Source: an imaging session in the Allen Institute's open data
# A motor cortex neuron that controls reward rises and falls every few minutes

For 18 minutes, one excitatory neuron in a mouse's motor cortex decided how fast a water spout came to the animal's mouth. The usual story of such an experiment is that the chosen cell grows steadily more active. This one did not. It rose and fell in four long waves, with crests three to four minutes apart, and the mouse's performance rose and fell with it.

Beneath the waves, the cell behaved like a neuron concerned with starting an action. It fired when each trial opened and again just before the tongue began a bout of licking. Its most active periods brought the water quickly, yet earned no more rewards per minute than its moderate ones, because it was then slow to fall quiet. Few neighbours shared its slow waves, but tiny shifts of the brain did, which hints at changes of posture. All of this comes from one session in one mouse.

## The circuit and the task

The cells lay 125 micrometres deep in primary motor cortex, in upper layer 2/3, of a head-fixed, five-month-old female mouse. Pyramidal neurons in this layer combine input from sensory cortex, thalamus and each other, and feed the deeper layers that address the brainstem and spinal cord. Here they made the calcium indicator jGCaMP8s, which brightens after spikes. Nineteen hand-picked cells were followed at 19 frames per second. Activity is given as a percentage of a cell's average fluorescence.

One cell, the conditioned neuron, was linked to the spout. Each trial began with the spout withdrawing and a tone sounding. Whenever the cell's fluorescence exceeded a threshold, the spout stepped forward, faster for brighter signals. If it covered 6 millimetres within 10 seconds, a lick released water. After a reward, the next trial could not begin until the cell had stayed below threshold for a fifth of a second. The task therefore asked the neuron first to turn on and then to turn off. The threshold lay close to the cell's silent level, and the signal exceeded it 80% of the time.

The cell's signal predicted the spout's travel time to within about 0.2 seconds on a typical trial. The mouse succeeded on 91 of 96 trials, even though the experimenter made the task harder five times, until the same speed needed about ten times as much signal above threshold. Comparisons of timing and reward below leave out the first six trials, when the threshold was set so low that the cell once took 68 seconds to get beneath it.

Activity was unevenly spread. The conditioned neuron produced about nine large bursts a minute, each typically 48% high and 1.1 seconds wide, and about a third of all such bursts in the sample. Eight other cells produced between 0.3 and 6 a minute. The remaining ten produced almost none, although small events would have been lost in noise. Their average serves here as the background, which probably comes mostly from the surrounding mesh of axons and dendrites.

## The neuron moved in waves and showed no clear learning

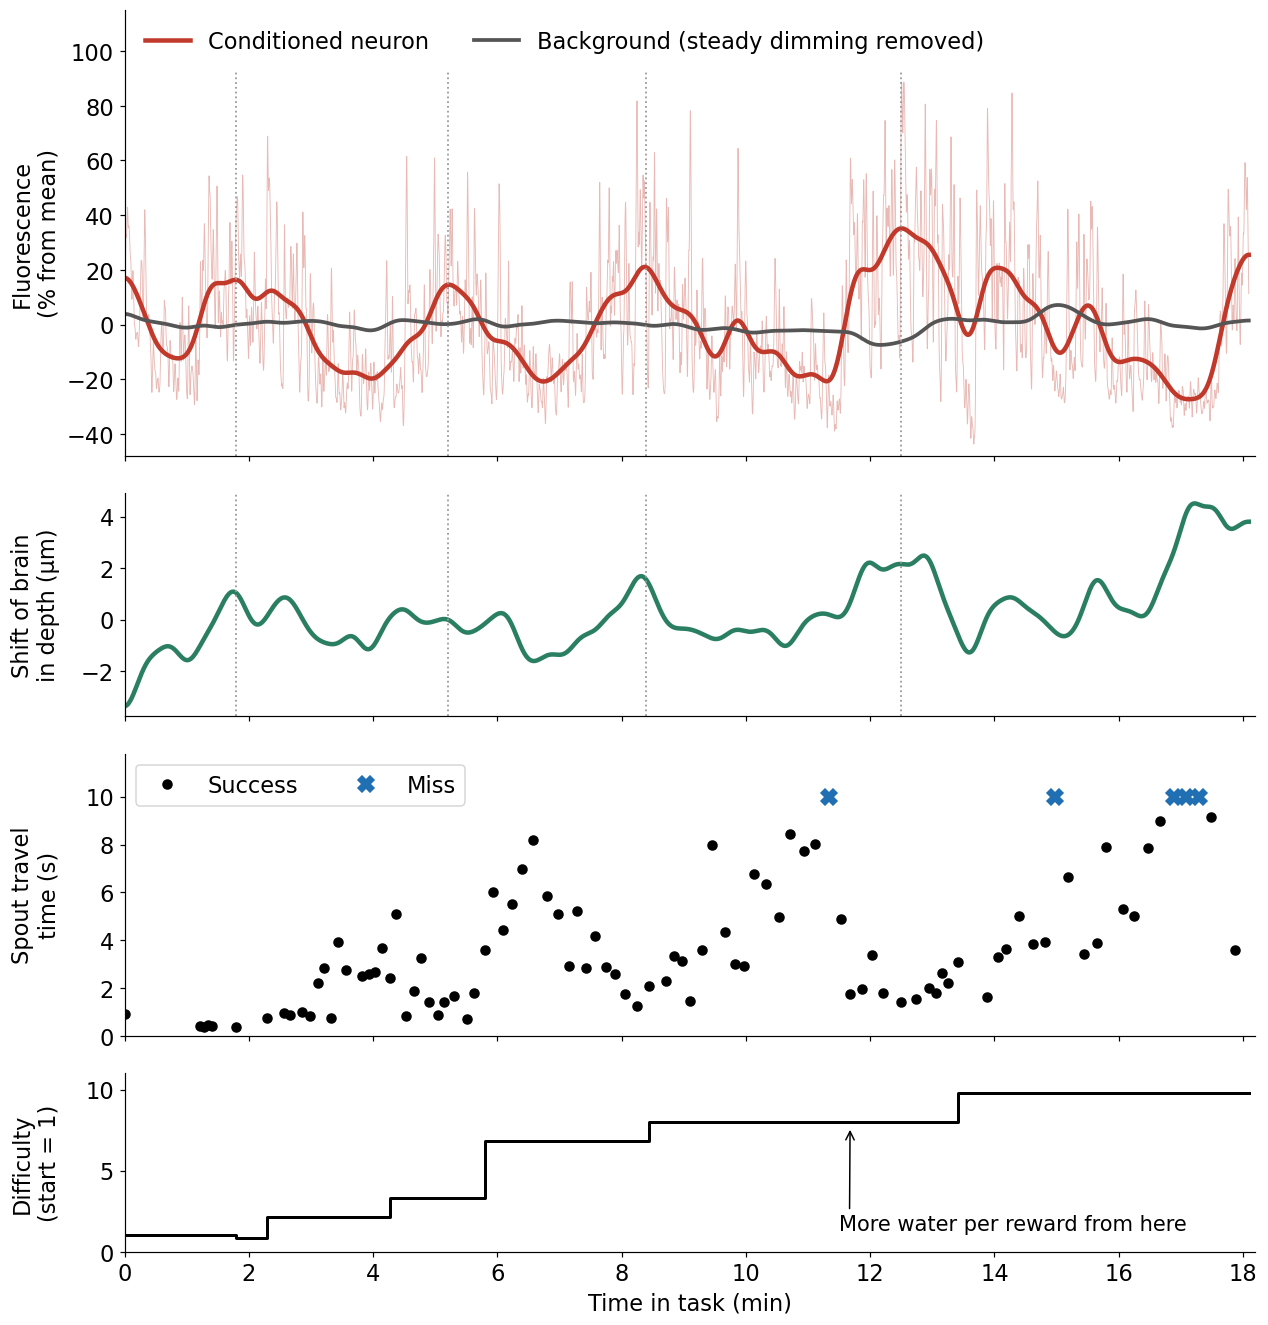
The conditioned neuron reached crests at about 1.8, 5.2, 8.4 and 12.5 minutes, the last with a second peak at 14, and was climbing again when the session ended. Crests stood 15 to 35% above its mean, and the troughs after them 20 to 27% below. In the highest third of the session the cell burst 13 times a minute, and in the lowest third four or five times. Spout travel took one or two seconds near the later crests and eight seconds or more in the later troughs. All five misses came in the last seven minutes, when the cell was low and the task was hard.

The waves reached beyond the part of the trial in which activity was useful. When the cell was high early in a trial, it had also been high before the trial and stayed high during drinking (rank correlations of 0.68 for both). Its level carried over from one trial to the next with a correlation of 0.65, and this memory faded over about four trials. The spacing looks regular, but four cycles cannot establish a rhythm. Random drift with the same memory looked at least as periodic in a fifth or more of simulations.

Across the waves there was little net change. Activity during spout travel differed by under 1% between the two halves of the session. Allowing for the background, which dimmed by 16% from start to finish, gives a rise of 9%, with no reliable trend. The cell did not consistently answer a harder task either: over the next five trials it rose after two of the increases and fell after three. Most increases came near crests, when a fall was likely anyway.

This differs from the average result in this task. Daie and colleagues (2026, bioRxiv preprint) report that the conditioned neuron's response roughly doubles by the fortieth trial. Here the cell was about a quarter dimmer in trials 31 to 40 than in the first ten, because those trials fell in a trough. Trials near the next crest would have given a quite different impression.

The waves were not a general brightening. Between its high and low thirds the cell differed by 45% and the background by under 1%. They did, however, go with movement of the brain, which lay one or two micrometres from its trough position at each crest. Depth and activity correlated at 0.64 over the first 16.5 minutes. A larger shift then broke the link, leaving about 0.3 for the whole session.

Changing focus may therefore contribute to the waves, but is unlikely to be their main cause. At the same measured depth, the cell was still about 16% above its mean in its high third and 15% below in its low third. More probably the mouse took up and then abandoned a posture or movement that both displaced the brain and drove the cell.

## The opening of a trial excited the cell from the outset

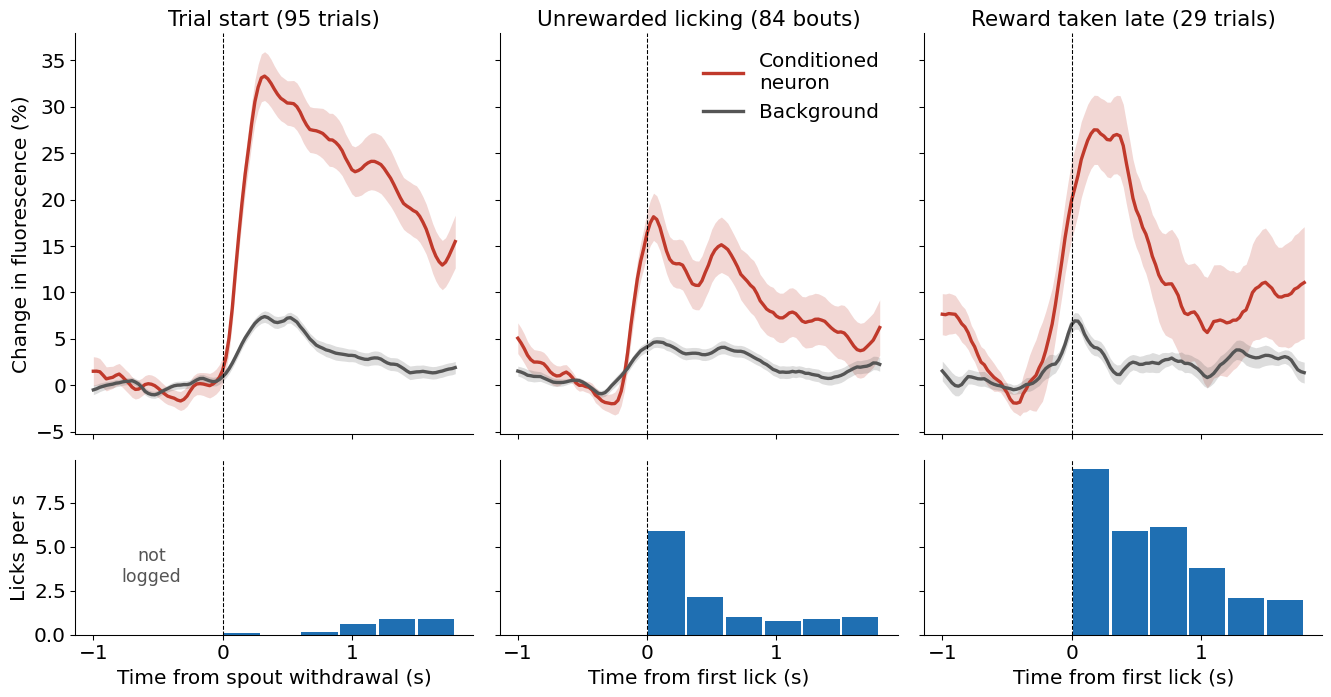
When the spout withdrew, the conditioned neuron brightened by 29% on average, and it rose on 89 of 95 trials. The response was half complete in about 0.13 seconds and peaked at 0.3 seconds. It began before the logged time of the tone, so the sound or touch of the retreating spout is the more likely trigger. It was just as large on trials with no early tongue contact.

Eighteen of the 19 cells brightened at that moment, the typical neighbour by 8%. Much of this was shared background. Only eight cells responded beyond it, and the conditioned neuron's excess was more than twice the next largest. The background response was about 9% over the first twenty trials and then held near 6%. The conditioned neuron's response instead grew, from 24% in the first half of the session to 34% in the second. That is the best hint of learning in the session, but the cell's slow fluctuations could have produced such a trend by chance (p = 0.19).

This well-timed response gave only a modest advantage. Had each trial started at a random nearby moment in the same activity, travel would have averaged 4.4 seconds instead of 3.9, with almost the same success rate. Even the cell's activity in the rest period just before the task would have won about 83% of trials, against the actual 94%, though at half the speed. Two earlier rest periods would have won 71% and 100%. A high success rate therefore says little about skill here.

Daie and colleagues chose cells with weak responses to the trial's start, so that the mouse would have something to learn. This cell already responded by 19% over the first twenty trials, probably to an alerting or orienting input that reaches much of the local circuit. It may have had little need to change. Whether earlier training had built that response is unknown.

## The cell marked the start of licking more than licking itself

A cell that drives the spout must be active shortly before reward, so a peak at that time proves nothing. Two other situations reveal the cell's own preference. On 84 occasions the mouse resumed licking the stationary spout after a pause, with no new water on offer. The conditioned neuron rose from its level in the pause in 70 of them, by 15% on average, against 4% for the background. On 29 trials the mouse collected its water at least 0.8 seconds after the spout had arrived. The cell sagged during the delay and then rose again with the first lick in 28 of them, by 25%.

The rise was half complete roughly a tenth of a second before the tongue touched, so it cannot be a response to water. Nor did it last through the bout. Within a second of reward the cell had dropped by 23% from its peak, falling on 82 of 91 trials, while the mouse was still licking more than five times a second.

Two neighbours also fired at the start of both kinds of bout. A third rose mainly when the lick collected water, by 17% above background compared with 4% for unrewarded licks. In a neighbouring premotor area, neurons are known to fire most at the start of a licking bout rather than with each lick (Giordano and colleagues, 2023, Journal of Neuroscience). The cells here probably carry a similar signal for launching an action, though the action could be a jaw, forelimb or postural movement that accompanies licking. One guess is that the mouse moved the spout partly by making such preparatory movements. Licks that missed the spout went undetected, so this remains untested.

## Time gained before the reward was lost after it

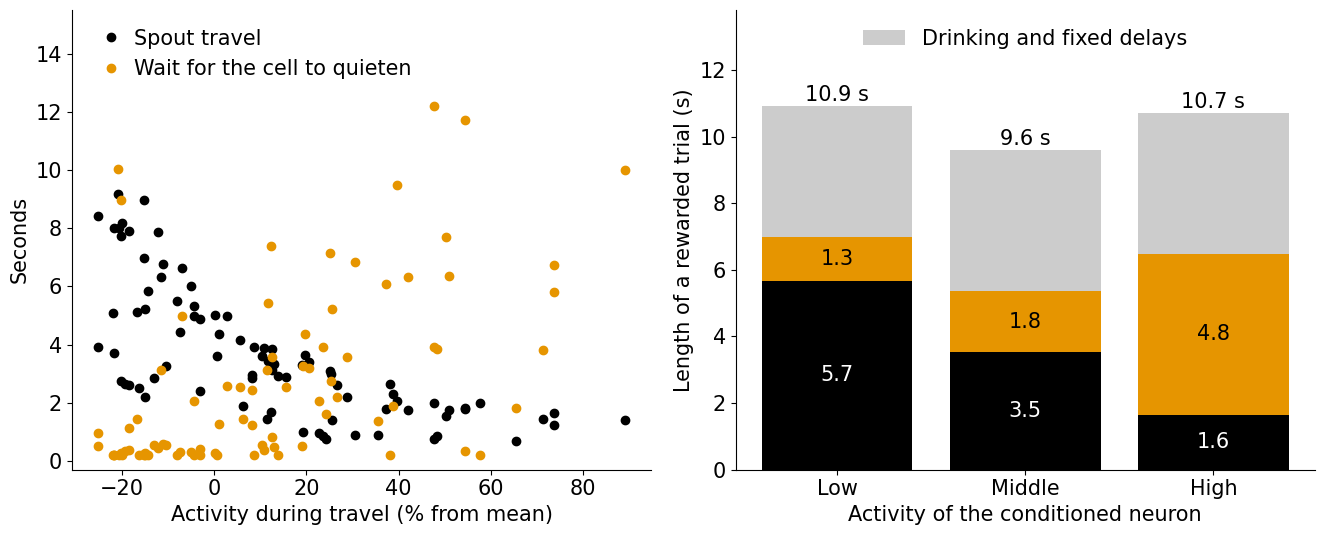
The more active the neuron, the sooner the water came. From the least active third of rewarded trials to the most active third, spout travel shortened from 5.7 to 1.6 seconds. But the wait for the cell to fall quiet lengthened from 1.3 to 4.8 seconds. The whole trial took 10.9 seconds at low activity and 10.7 at high activity. Across 84 trials, activity correlated strongly with travel time (−0.77) and with the wait (0.55), and hardly at all with the total (−0.06).

Once misses are counted, low activity was the worst option, at 13.3 seconds per reward, a cost that appeared only after the task became hard. Middle activity gave 9.6 seconds and high activity 10.8, too close to rank with confidence.

The waits arose because a slowly changing cell had to get beneath a low threshold. Near a crest its level between bursts was about 30% higher than in a trough. Single bursts lasted about a second, so the fading of the indicator cannot account for waits of five to twelve seconds. The cell was probably still firing, and the mouse usually went on licking the spout. Daie and colleagues also saw waits lengthen as conditioned neurons grew more active, but their mice still gained in reward rate. Here, on rewarded trials, the cost cancelled nearly all of the gain.

This suggests an explanation for the waves, which is only a guess. Low activity risks a miss, while high activity earns nothing extra. An animal that corrects its overall effort sluggishly would overshoot in both directions.

## In a deep trough the cell stopped answering

Near the end, the neuron went nearly silent for 35 seconds and the mouse missed three trials in a row. The cell's fluctuations shrank to a sixth of their usual size, although noise crossing the threshold still carried the spout three quarters of the way. Its response to the trial's opening vanished too. Over all five misses that response averaged 4%, against 31% on successes, although misses are by definition trials with little activity. The response is evidently not an obligatory reaction to a sound or a touch. It depends on the state of the cell or the animal.

As the next trial crept to success, the mouse licked and the cell came back, 65% brighter than during the lapse, with the focal plane unchanged to within a micrometre. Mice are known to switch between engaged and disengaged states lasting minutes (Hulsey and colleagues, 2024, Cell Reports), and this may have been a short disengagement. The mouse was probably not resting, since its brain jostled sideways about twice as much as usual. Growing satiety may have played a part: it made about six licks just after each reward in the last third of the trials, down from eight, though the rewards had also become larger.

## Neighbours shared brief surges but mostly not the waves

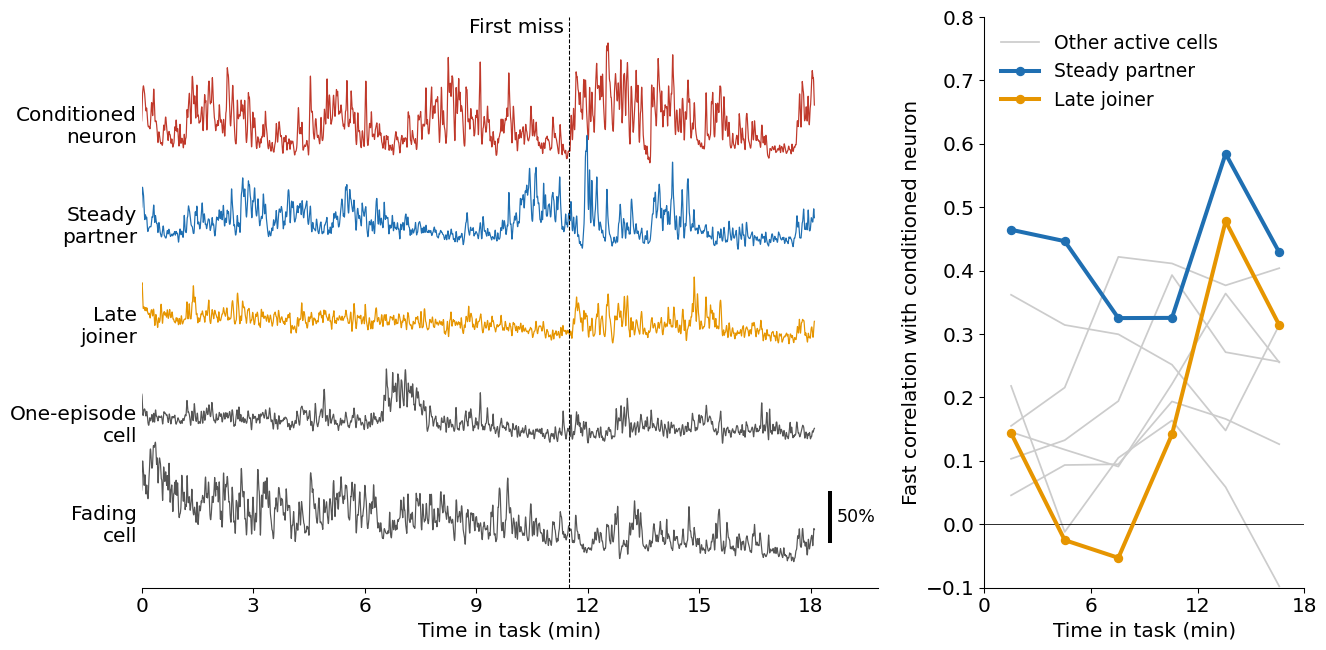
From second to second, the nine active cells tended to rise together, and all 36 of their pairs were positively correlated (median 0.24). Nearly all of this was one signal common to the whole field, background included. Beyond it, the typical pair was almost unrelated (median below 0.05). The conditioned neuron did have one steady partner, the cell that preferred rewarded licks. Their correlation beyond the background was about 0.4, and little of it came from their common responses to trial starts, licks and rewards. The other 18 cells together predicted 38% of the conditioned neuron's fast variation in held-out time, and the background alone about 20%.

Over tens of seconds to minutes, the conditioned neuron parted company with the background, and only one neighbour followed it closely. Even the steady partner took its own slow course (correlation 0.14), with one of its strongest spells falling in the conditioned neuron's third trough. Another cell had a single 66-second episode of raised activity during the second trough, in which its response to trial starts was twice its session average. One of the lick-onset cells faded by 42% between the first and last three minutes, three times as much as the background.

These cells seem to receive a common brief input, although shared stray light and brain movement could add to that impression. Something more selective sets how strongly each responds in a given minute. A single arousal signal acting on all cells alike would not produce this pattern. Changes in the details of movement could, as could slow changes in inhibition or excitability. An 18-minute recording holds few slow events, so weak slow coupling could have been missed.

## The first failure was followed by a surge that a neighbour joined

The mouse's first miss came on trial 64, after the cell had been sinking for three minutes. Two trials later the cell had begun its tallest wave, running 60% brighter over four trials than over the four ending in the miss. At the same time a nearly silent neighbour began to burst with it. Their fast correlation was 0.03 before the miss, within the range of chance, and 0.42 afterwards, far outside it. This late joiner was the one cell that closely tracked the conditioned neuron's slow course (correlation 0.7), and it had done so faintly even before the miss (0.5).

It is tempting to say that failure prompted a new strategy that drew on a somewhat different set of cells. The evidence is thin. Misses happen in troughs, from which the cell can only rise, and the first three waves rose without any miss. The brain shifted by two micrometres with the surge, so posture or focus may have changed. The experimenter also opened the water valve for 50% longer from trial 66 onward. The surge began before the first larger reward arrived, so extra water did not start it, but may have sustained it. A change this abrupt is more easily explained by a switch of input than by gradual strengthening of synapses.

## What this session adds

The conditioned neuron's activity had two parts: brief bursts at the start of trials and actions, partly shared with the surrounding tissue, and a slow level that few neighbours shared and that may reflect posture. The slow level set the pace of the spout and the length of the wait afterwards. Its swings within a few minutes were much larger than any net change over the session. For a cell like this one, a rise over twenty or thirty trials need not mean that anything lasting has been learned.

